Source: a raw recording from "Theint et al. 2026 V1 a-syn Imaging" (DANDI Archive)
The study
The authors inject primary visual cortex (V1) of Thy1-jRGECO1a mice with alpha-synuclein pre-formed fibrils, which seed aggregates, or a control solution, and image awake mice through a cranial window over the following months, to ask how cortical alpha-synuclein pathology affects spontaneous and visually evoked activity.

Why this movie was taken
It is one of many raw recordings, not selected for its content. Awake, head-fixed mouse, 3 months after injection; fibrils or control is not stated. Two-photon imaging of upper-layer V1. jRGECO1a, a red calcium indicator, brightens in neurons and their processes when they fire; it does not report aggregates. Left: fluorescence. Right: the same field as rise above each pixel's 30th percentile, black 0% to white +60%; faint flickering grain is photon noise. By protocol, gratings drifting in one of 8 directions were shown to the opposite eye for 1 s, with 3 s of gray between; onsets and directions are not recorded. Excerpt of 59.6 s, 150 frames, four raw frames (10 Hz) averaged per frame, about 0.4 s each; 1.1 µm per pixel. Frames were rigidly aligned; motion in depth remains, and bleaching is uncorrected.

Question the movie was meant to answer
Which neurons or processes, if any, change in fluorescence during grating presentation, when, and where in the field?

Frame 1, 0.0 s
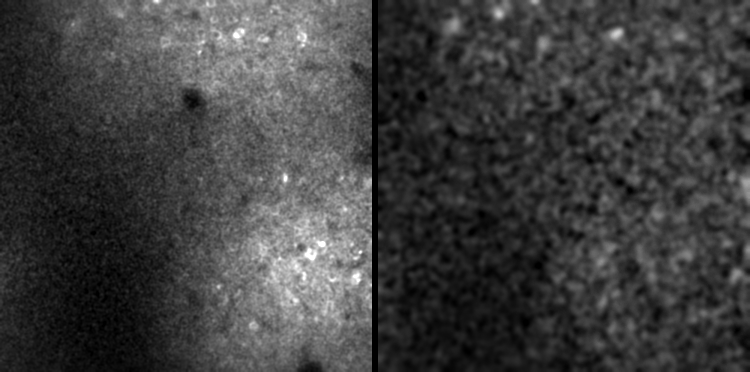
This is upper-layer visual cortex in an awake mouse, where Thy1-driven jRGECO1a labels mainly excitatory pyramidal neurons and the felt of dendrites and axons between them. When such a neuron fires, calcium enters through voltage-gated channels and binds the sensor, which brightens within tens of milliseconds; in V1 of Thy1-jRGECO1a mice the signal then halves in about 0.11-0.18 s (PMC6181368). In mouse V1, many neurons respond to only some grating directions, so each 1 s stimulus should recruit a sparse subset. The experiment asks whether seeded alpha-synuclein alters that recruitment, but this animal's treatment is unknown.

Labelled somata gather in two groups, one near a round dark gap, probably a vessel in cross-section, and a denser one across the field. Several appear as rings because the sensor is largely kept out of the nucleus. The compact, very bright spots may be sensor accumulated in lysosomes, known for jRGECO1a (PMC4846379, PMC6181368), rather than active cells. The broad dim flank probably reflects overlying vessels or uneven expression.

The neuropil is broadly raised at this moment, about 16% above its low points, in both groups and, as a proportion, in the dim flank too. Few somata stand out above it: one bright soma in the group near the gap, a few neighbouring spots and a patch at the field's edge. One frame cannot separate firing from movement in depth, nor tie it to a grating.

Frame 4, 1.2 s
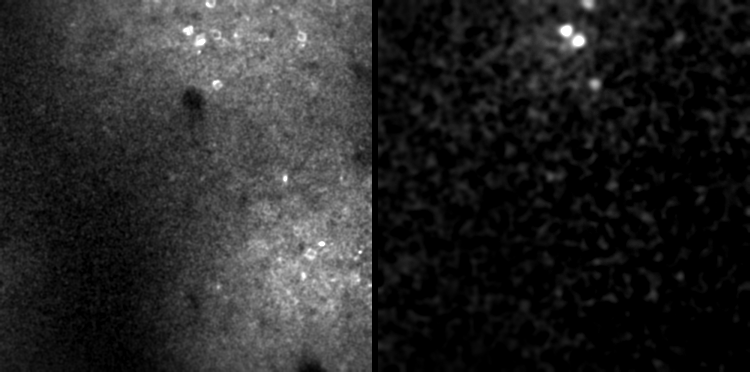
A few neurons near the presumed vessel fire while the tissue around them quiets. One soma brightens first, at 0.8 s. By 1.2 s its immediate neighbour has joined it, both at or near the +60% display limit, with a weaker rise in a ring-shaped soma beside the vessel and another at the field's edge. Calcium entry during spike bursts probably explains these abrupt, cell-sized rises. A depth shift is less likely, because nearby somata and the steady compact spot in mid-field barely change.

Meanwhile the diffuse neuropil signal falls across the field, from about 16% above its low points at 0.0 s to about 3% at 1.2 s, and the soma active at 0.0 s has already dimmed by 0.4 s. The stepwise fall suggests waning of an earlier shared input, such as a grating or a change in arousal. The denser group joins little. Shared grating preference or spontaneous co-firing could both recruit so few neighbours; without onset times, this interval cannot tell which.

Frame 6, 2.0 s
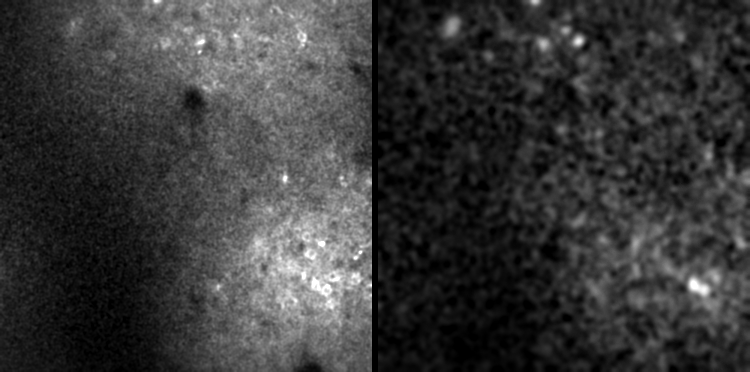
Firing shifts from the neurons near the presumed vessel to the denser group, as diffuse neuropil signal recovers. The ring-shaped soma beside the vessel dims first, by 1.6 s. The two bright neighbours outlast it and fade together: by 2.0 s the first has fallen to about half its peak and the second is still clearly raised, as expected when spiking slows and calcium is pumped out. In the denser group, one soma rises moderately at 1.6 s and an adjoining soma joins more strongly at 2.0 s. A weak, broad patch also appears beyond the first group, perhaps a soma slightly out of focus.

The neuropil rises at 1.6 s, and by 2.0 s is strongest around the denser group, suggesting shared input to dendrites and axons there. The steady cells keep their outlines and the mid-field compact spot stays steady, so movement in depth is not needed to explain the change. The handover could reflect a new grating, the end of one, or spontaneous activity.

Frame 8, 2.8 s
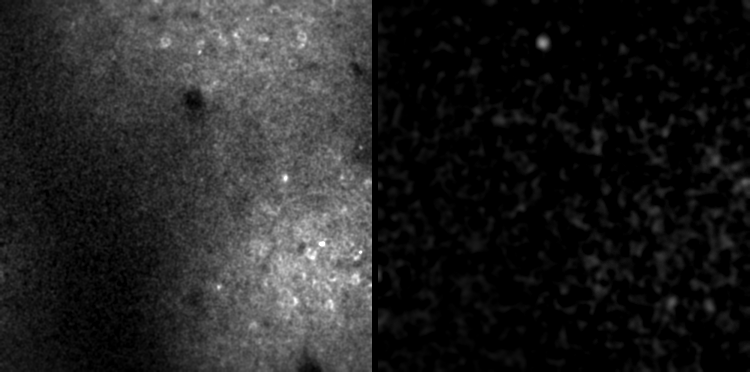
The burst of activity spreads within the denser group, then collapses. At 2.4 s, one of the two adjoining neurons stays bright while its partner dims, and two more somata join farther from the vessel. By 2.8 s the first has faded and the newcomers are only faintly above baseline. Staggered spiking within one local population probably explains this sequence.

Near the vessel, the bright pair has largely dimmed by 2.4 s, but another ring-shaped soma has climbed to about 50% and remains clearly elevated at 2.8 s, so its calcium outlasts the general quiet. A cell at the field's edge beyond the vessel is also strongly active at 2.4 s.

The neuropil stays raised at 2.4 s, about 14% above its low points, then drops almost to them everywhere by 2.8 s. The steady cells stay sharp through the drop, and in these mice the sensor's signal can halve in under 0.2 s (PMC6181368), so the end of a shared input is explanation enough without movement in depth. Whether a grating ended remains unknown.

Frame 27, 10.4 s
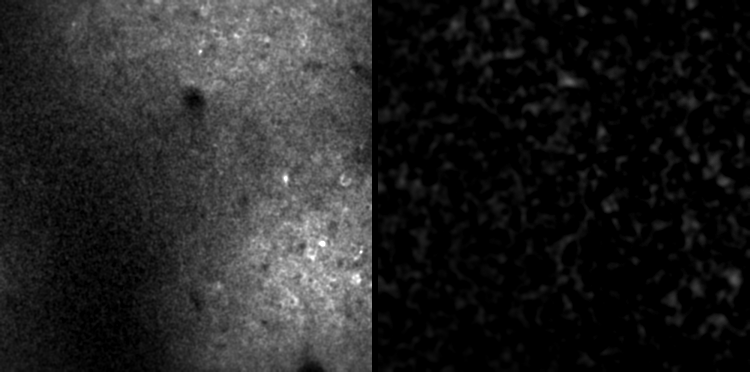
Two waves of diffuse neuropil signal pass, each with a different set of firing neurons, and after the second fades two neurons at the denser group's far edge fire on their own. The ring-shaped soma near the presumed vessel peaks again at 3.6-4.0 s, probably through further spiking, and is back near baseline by 4.4 s, while the neuropil rises modestly to a peak at 4.0-4.4 s. At 6.4 s scattered sites in and near the denser group are moderately active. After a near-silent moment at 6.8 s the neuropil rises at 7.2 s and stays up until 8.8 s, highest at 8.4 s, with the strongest firing among cells beyond the vessel at the field's edge at 8.0 s.

The two peaks lie 4 s apart, matching the stimulus cycle, but two waves cannot establish grating drive, and the rise at 2.0-2.4 s fits that rhythm poorly; arousal could also contribute.

The field is quiet at 9.2 s. At 9.6-10.0 s one far-edge soma of the denser group fires strongly, reaching about 50%, and at 10.0 s a ring between the groups joins at nearly 40%. Both have mostly dimmed by 10.4 s as the neuropil quiets, as expected when spiking stops and calcium is cleared.

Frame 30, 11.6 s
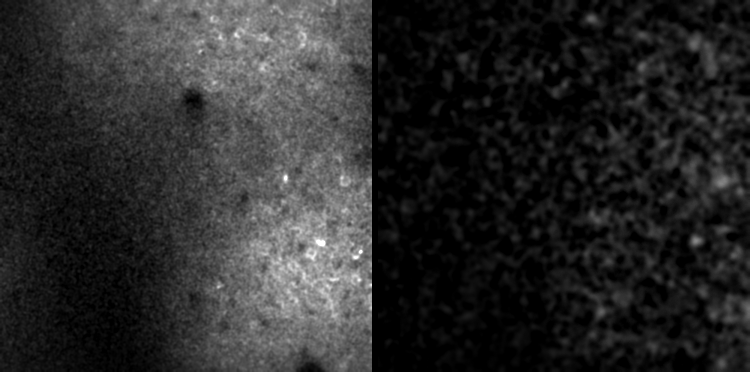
The cortex reaches its quietest point yet, then diffuse neuropil signal returns. Two small sites at the field's edge beyond the vessel rise weakly at 10.8 s and are gone by 11.2 s, when almost all of the tissue sits at or below baseline. At 11.6 s the neuropil brightens within a single frame across the well-labelled side of the field, probably as shared input reaches many dendrites and axons.

Few somata stand out. The ring between the groups rises to about 27%, as does a compact bright site in the denser group, with weaker patches at the field's edge. That ring is prominent only when its calcium signal is raised, as at 10.0 s and now, and fades when it is not, as at 11.2 s, so renewed firing is the simplest reading.

This third broad rise follows the waves that peaked near 4.4 and 8.4 s by roughly one stimulus cycle, which modestly strengthens the case for grating drive. Without onset times, though, arousal or movement remains possible.

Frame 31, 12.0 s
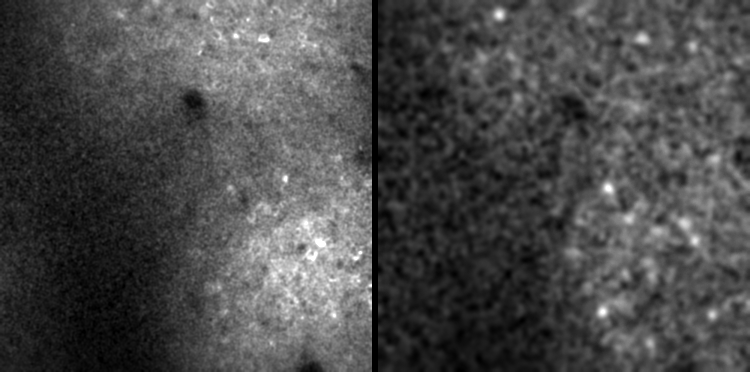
The diffuse neuropil signal climbs much further, to about 23% above its low points, the strongest broad rise so far. It spans both groups and is proportionally as large in the dim flank, as expected if much of it comes from dendrites and axons spread above, below and within the focal plane. Compact sites stand out above it at roughly 40-55%: one at the near side of the denser group, several within that group, one farther toward its edge, and two among and beyond the cells near the vessel.

Shared input to many dendrites and axons, with a scattered subset of neurons firing, best explains this. The steady rings in the denser group and the compact mid-field spot keep their form and brightness, so neither a large depth shift nor a gain in the whole image is likely; small shifts of a few micrometres cannot be excluded. In mouse V1, neuropil responds to moving gratings more reliably than single somata do (PMC5519560), and this peak comes one cycle after the wave that peaked at 8.4 s, which strengthens the case for grating drive. Arousal or running could still produce such a rise.

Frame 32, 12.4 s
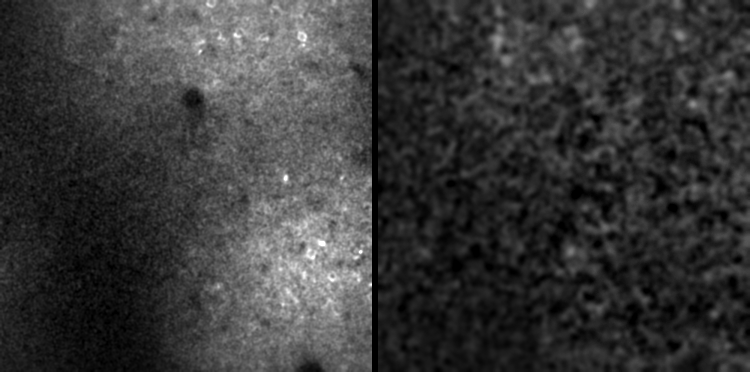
The broad rise subsides, and the firing neurons fall silent faster than the neuropil does. By 12.4 s, every compact site that stood out at 12.0 s has dropped from about 42-56% to 12-22%, close to the level of the tissue around it. The neuropil is only about half down, from roughly 23% to 12% above its low points, and remains higher than at 11.6 s. In V1 of Thy1-jRGECO1a mice the signal halves in about 0.11-0.18 s after the response ends (PMC6181368), so a brief spike burst that stopped soon after 12.0 s would have cleared within this one frame; no movement in depth is needed. The slower neuropil probably sums many processes whose activity ends at different times.

Several ring-shaped somata beyond the vessel are now modestly raised, including one that fired at 0.8-1.6 s, while the mid-field compact spot and the denser group's rings keep their form. The 11.6-12.4 s wave thus lasts about 1 s, comparable to a grating, though its onset cannot be checked against the stimulus.

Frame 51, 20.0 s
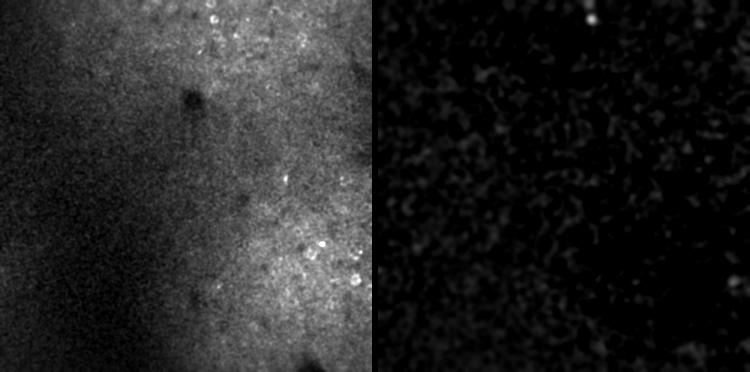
A pair of neurons near the presumed vessel fires again, at the same point in the 4 s cycle as before, among small, changing sets of active cells and near-silent periods. The soma that led at 0.8-1.6 s is raised by over 30% at 12.8-13.2 s. Its neighbour reaches the display limit at 16.4 s, when neuropil peaks about 16% above its low points, and the first soma follows at 16.8 s. That order reverses the one at 0.8-1.2 s, but all three bouts fall roughly 0.4-1.6 s after a multiple of 4 s.

Other cells take turns. At 14.8 s one soma fires beyond the vessel; at 16.0 s two neighbours in the denser group brighten strongly and a third more weakly, and are quiet again by 16.8 s. At 18.8 s a different soma on that group's near side fires strongly with a second neuropil rise. By 20.0 s both have dimmed, while one neuron at the field's edge beyond the vessel brightens. At 13.6 and 17.6-18.4 s almost no tissue exceeds baseline, yet familiar rings stay in focus, so these lulls are probably real.

The 16.4 s peak continues the series at 4.4, 8.4 and 12.0 s, and the pair's repeated timing favours grating drive. The 18.8 s rise and low neuropil at 20.0 s do not fit, so other input also acts.

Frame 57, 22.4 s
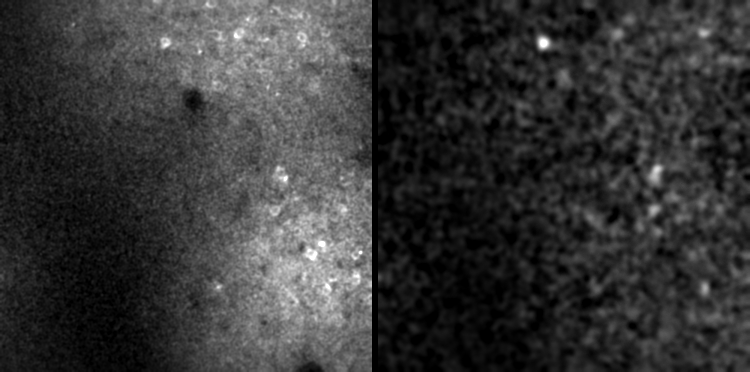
Two neighbouring neurons beyond the vessel fire in succession, the cortex falls nearly silent, and then diffuse neuropil signal surges within one frame. The field-edge soma active at 20.0 s is already dimming at 20.4 s, when a second soma, closer to the vessel, rises abruptly to about 44%; it falls to 32% at 20.8 s and 11% at 21.2 s. Its ring stays visible and the surrounding cells hold focus, so this is probably calcium clearing after spiking stops, and the quiet at 21.6-22.0 s is probably a real lull.

At 22.4 s the neuropil jumps to about 13% above its low points. The ring-shaped soma near the vessel that was active at 2.0-4.0 s fires strongly again, near the display limit, and another soma beside the mid-field compact spot reaches about 45%, with moderate rises in the denser group. The compact spot and the denser group's rings remain in place, so firing is more likely than a depth shift.

This surge falls about 2 s away from the earlier 4 s series, yet the same soma was active at 2.4 s, at the same point in the cycle. A second response, for example after a grating ends, or spontaneous activity could explain it.

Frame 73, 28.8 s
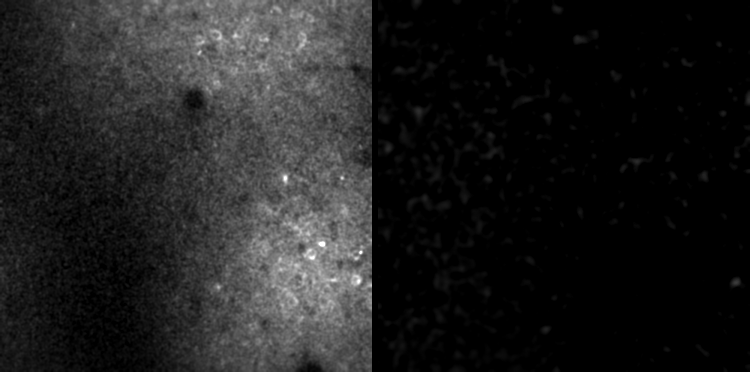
The cortex passes through several brief, local bouts of activity and then falls almost completely silent. By 23.6 s the broad signal has eased and the bright soma near the vessel has dimmed, while two adjoining neurons in the denser group are strongly active. One is a ring at 22.4 s, looks filled in at its peak and is a ring again by 28.8 s, so spike-driven calcium entry is more likely than a cell moving into focus. Both are fading at 24.0 s, as a modest neuropil rise passes, and are near baseline by 24.4 s.

The soma that fired at 0.8-1.6, 12.8 and 16.8 s is moderately raised again at 25.2 s, its usual point in the 4 s cycle. At 25.6 s neuropil rises mainly around and beyond the vessel, with a compact site at the vessel's rim that could reflect vessel movement. At 26.4 s a neuron on the denser group's near side fires strongly, near 57%, as neuropil rises around it.

Weak diffuse signal persists and rises once more at 28.0-28.4 s, then drops almost everywhere by 28.8 s, with the mid-field spot and denser-group rings still sharp, so this is probably a real lull. The rises at 24.0 and 28.0-28.4 s, though small, and the soma's repeat both fit the early 4 s rhythm and modestly support grating drive.

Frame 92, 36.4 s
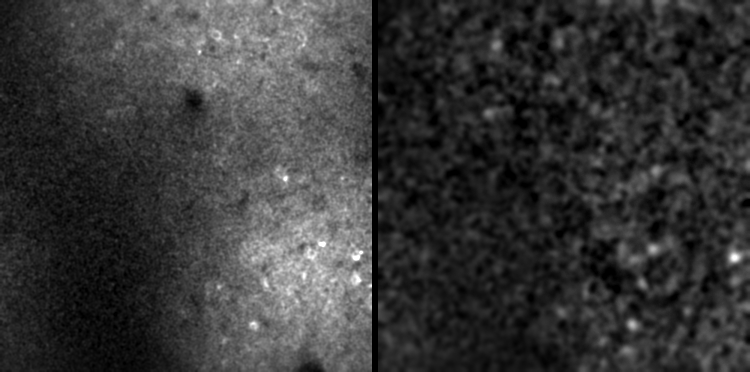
Sparse, changing firing fills the interval between broad neuropil rises. At 29.6-30.0 s several sites brighten, with strong activity in one neuron at the field's edge and moderate activity near the denser group; both quiet by 31.2 s. A further neuropil rise passes at 30.8 s, with several active somata in the denser group, and a weaker one at 32.0 s. The ring-shaped soma near the vessel that was active at 2.4 and 22.4 s is moderately raised at 30.4-31.2 s. At 32.8-33.6 s the neuron that fired at 0.8-1.6, 12.8 and 16.8 s fires again, peaking near 37%, once more about 1 s after a multiple of 4 s.

At 34.0 s one neuron on the far side of the denser group fires strongly against quiet neuropil, with familiar rings in focus, favouring spike-driven calcium entry. From 34.4 s a neuron at that group's near edge brightens gradually, and at 36.0-36.4 s a far-side neuron reaches about 53%.

Neuropil then brightens widely at 36.4 s. Cells soften from 34.8 s and most clearly at 35.6 s, so movement may alter the gradual rises, but outlines are largely restored at 36.4 s. The 32.0 and 36.4 s rises fit the early 4 s rhythm and those at 30.0 and 30.8 s do not; the recurring neuron is the better evidence for grating drive.

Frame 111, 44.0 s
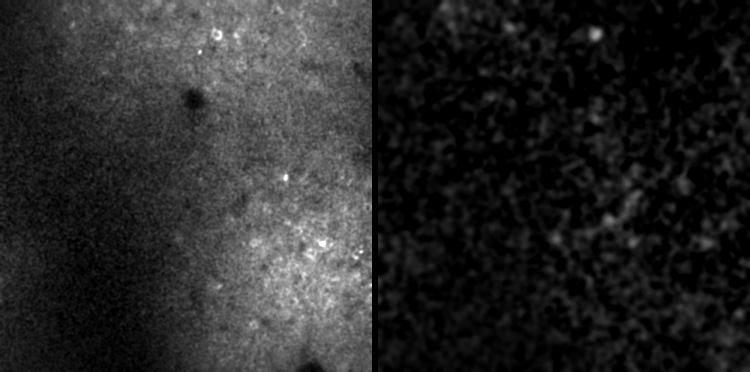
One neuron at the near edge of the denser group fires two strong bursts, and a broad neuropil wave passes during the clip's worst movement. The broad signal of 36.4 s is largely gone by 37.6 s. At 38.8 s cells smear along one direction and bright sites sit beside dark ones, so tissue movement, not firing, probably explains most of the apparent rises there, and outlines remain softened until about 41 s.

The edge neuron, already moderately raised at 36.4 s, is filled and at the display limit at 40.0-40.4 s. It falls to about a quarter by 42.0 s, rises again above 50% at 42.4 s and is near baseline by 43.2-44.0 s, so renewed spiking, rather than slow sensor decay, probably prolongs its signal. The far-side neuron of 36.4 s dims during the smear and is raised again at 39.6-40.8 s, though focus may contribute.

At 40.4 s the neuropil rises to about 18% above its low points, then is nearly gone by 41.2 s. Its timing fits the early 4 s rhythm, but the movement makes its size unreliable. Beyond the vessel, two neighbours rise at 41.6 s, one of them again at 42.4 s; at 44.0 s the ring-shaped soma that fired at 20.4 s is clearly raised, as neuropil starts to climb.

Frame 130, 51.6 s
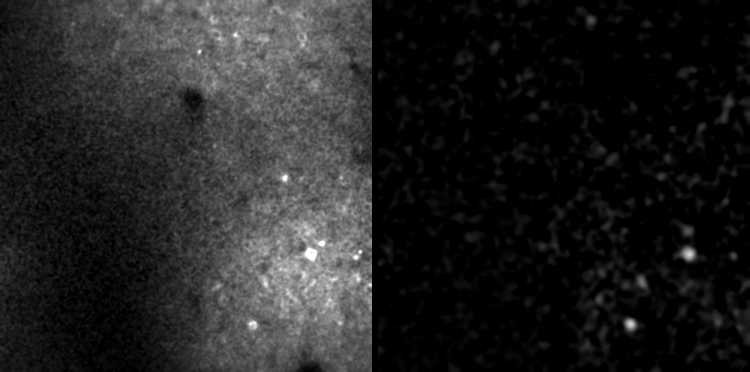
A broad neuropil wave opens the interval, then firing passes through single neurons until two in the denser group stay strongly active as the neuropil quiets. At 44.4 s the neuropil rises about 12% above its low points with few bright somata. The ring-shaped soma beyond the vessel is falling by 45.2 s, when one neuron near the mid-field spot rises. At 46.4 s a ring-shaped soma in the denser group fires strongly against nearly silent neuropil, and at 47.6 s another peaks near 44% and is fading by 48.0 s, before a smaller neuropil rise at 48.4 s. By 49.2 s the field is almost silent.

At 50.0 s two far-side neurons of the denser group fire, and at 50.4-50.8 s neuropil and scattered sites rise modestly. The mid-field spot gains a neighbour where a soma was active at 22.4 s, and several profiles soften slightly, so firing and a small movement may both contribute. At 51.2 s a field-edge soma beyond the vessel fires strongly for one frame. The near-edge soma of the earlier bursts stays bright to 51.6 s, and another within the group jumps from near baseline to above 40%, filling a ring visible at 44.0 s.

The 44.4 and 48.4 s rises fit the early 4 s rhythm; the 50.4-50.8 s rise falls between and may belong to another response or to spontaneous activity.

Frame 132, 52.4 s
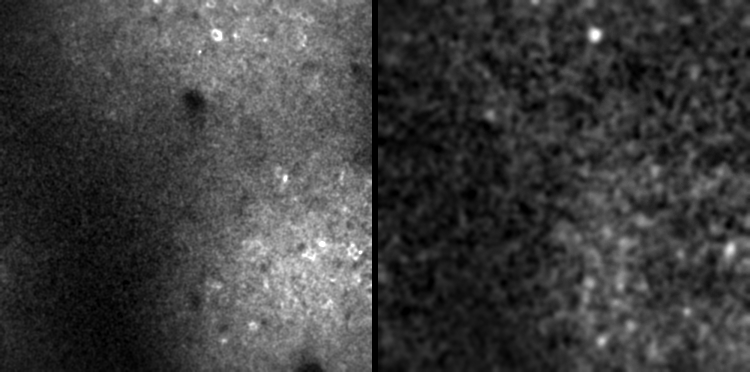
Firing in the denser group wanes as a broad neuropil rise builds and a neuron beyond the presumed vessel becomes strongly active. Of the two neurons left bright at 51.6 s, the one within the group falls by about half at 52.0 s and further at 52.4 s, while the near-edge one merely holds near 35% as surrounding neuropil rises around it. The first cell's opposite course to the neuropil suggests that its spiking stopped and calcium was cleared, its filled profile giving way to a ring.

By 52.4 s, neuropil is raised widely, about 15% above its low points, most clearly around the denser group. The soma beyond the vessel, near baseline at 52.0 s, is now a bright ring near the display limit, and a site on the denser group's far side approaches 50%. Steady cells and the mid-field spot hold their form, which favours firing over movement in depth.

That soma fired at 20.4 s and was raised at 44.0 s, so its bouts begin at or within about half a second of a multiple of 4 s, as this neuropil peak does. Repetition at one point in the stimulus cycle supports grating drive, although onsets are not recorded.

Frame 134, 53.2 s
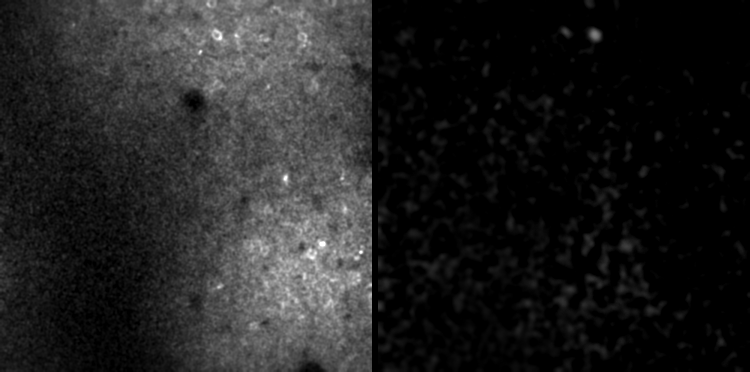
The broad neuropil rise ends, leaving the soma beyond the presumed vessel as almost the only clearly active neuron. That soma stays bright at 52.8 s and is still moderately raised at 53.2 s, as its ring remains in place. This graded decline favours real spiking followed by calcium clearance. A small neighbour is weakly raised at 53.2 s.

In the denser group, the far-side site fades by 52.8 s while two adjoining sites on the near side brighten. By 53.2 s they leave only a faint trace, so any firing there was probably brief.

Neuropil eases at 52.8 s, from about 15% to 10% above its low points, then drops almost to baseline everywhere within one frame. The end of a shared input can explain so quick a fall, because the sensor's signal halves in under 0.2 s in these mice (PMC6181368), and the cells that do not change keep their outlines. The rise lasts roughly 1 s, like a grating, but without an onset record that link rests on timing alone.

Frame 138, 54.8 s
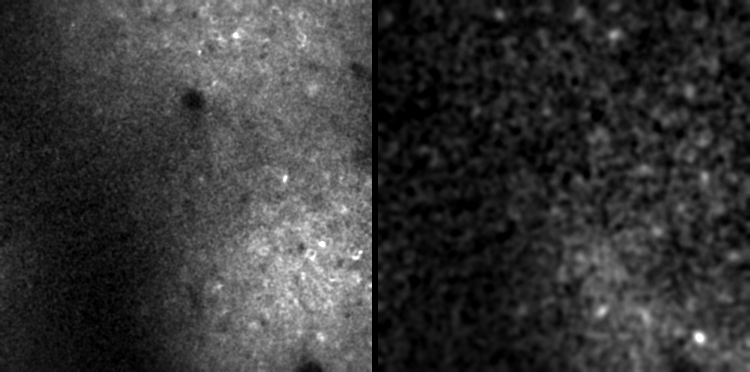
Diffuse neuropil signal returns after a brief, near-complete lull, as a changing set of neurons becomes active. By 53.6 s the soma beyond the presumed vessel is at baseline, so calcium clearance finished its bout. At 54.0 s neuropil rises broadly within one frame, and two sites in the denser group brighten; one is the near-side neuron that fired at 26.4 s, near 40%, which eases by 54.4 s as a compact neighbour of the earlier soma rises. At 54.8 s neuropil is strongest on the denser group's near side, where another site joins, and a cell toward the field's edge, moderately raised at 54.0 s, reaches the display limit.

Shared input with sparse spiking fits this turnover. The field-edge cell was also raised at 52.8 s and silent at 53.2-53.6 s, and steady cells keep their form, so firing is more likely than movement in depth.

This wave starts under 2 s after the 52.4 s peak, too soon for both to be responses to separate grating onsets 4 s apart. The near-side neuron's earlier bouts, at 6.4, 26.4 and 42.0-42.4 s, fall at this same point in the cycle, so one wave could follow a grating's onset and the other its end, or this one could be spontaneous.

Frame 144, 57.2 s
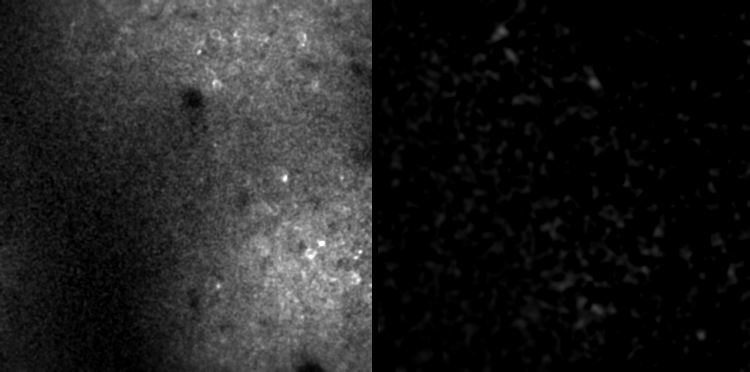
One neuron in the denser group fires a strong burst as the neuropil wave peaks, then the cortex falls almost silent. The field-edge cell that was strongest at 54.8 s is mostly dimmed by 55.2 s, when this soma brightens. It stays at the display limit with its ring filled through 55.6 s; by 56.0 s it is dimmer with the ring reopening, and by 56.4 s it is not far above the surrounding tissue. The ring stays in place throughout, so spike-driven calcium entry and clearance is the best explanation. An adjoining soma and near-side sites join at 55.6 s, as do two cells at the field's edge beyond the vessel. One of those is raised from 55.2 to 56.0 s, the other for a single frame, which the sensor's fast decay allows.

Neuropil fades over about 1.5 s, more gradually than earlier collapses, which favours waning input. By 57.2 s only traces remain beyond the vessel while denser-group rings stay visible, so the lull is probably real. The wave peaks at 55.6 s and is still about 8% above its low points at 56.0-56.4 s, so it spans the time the 4 s rhythm predicts, though its peak comes slightly early.

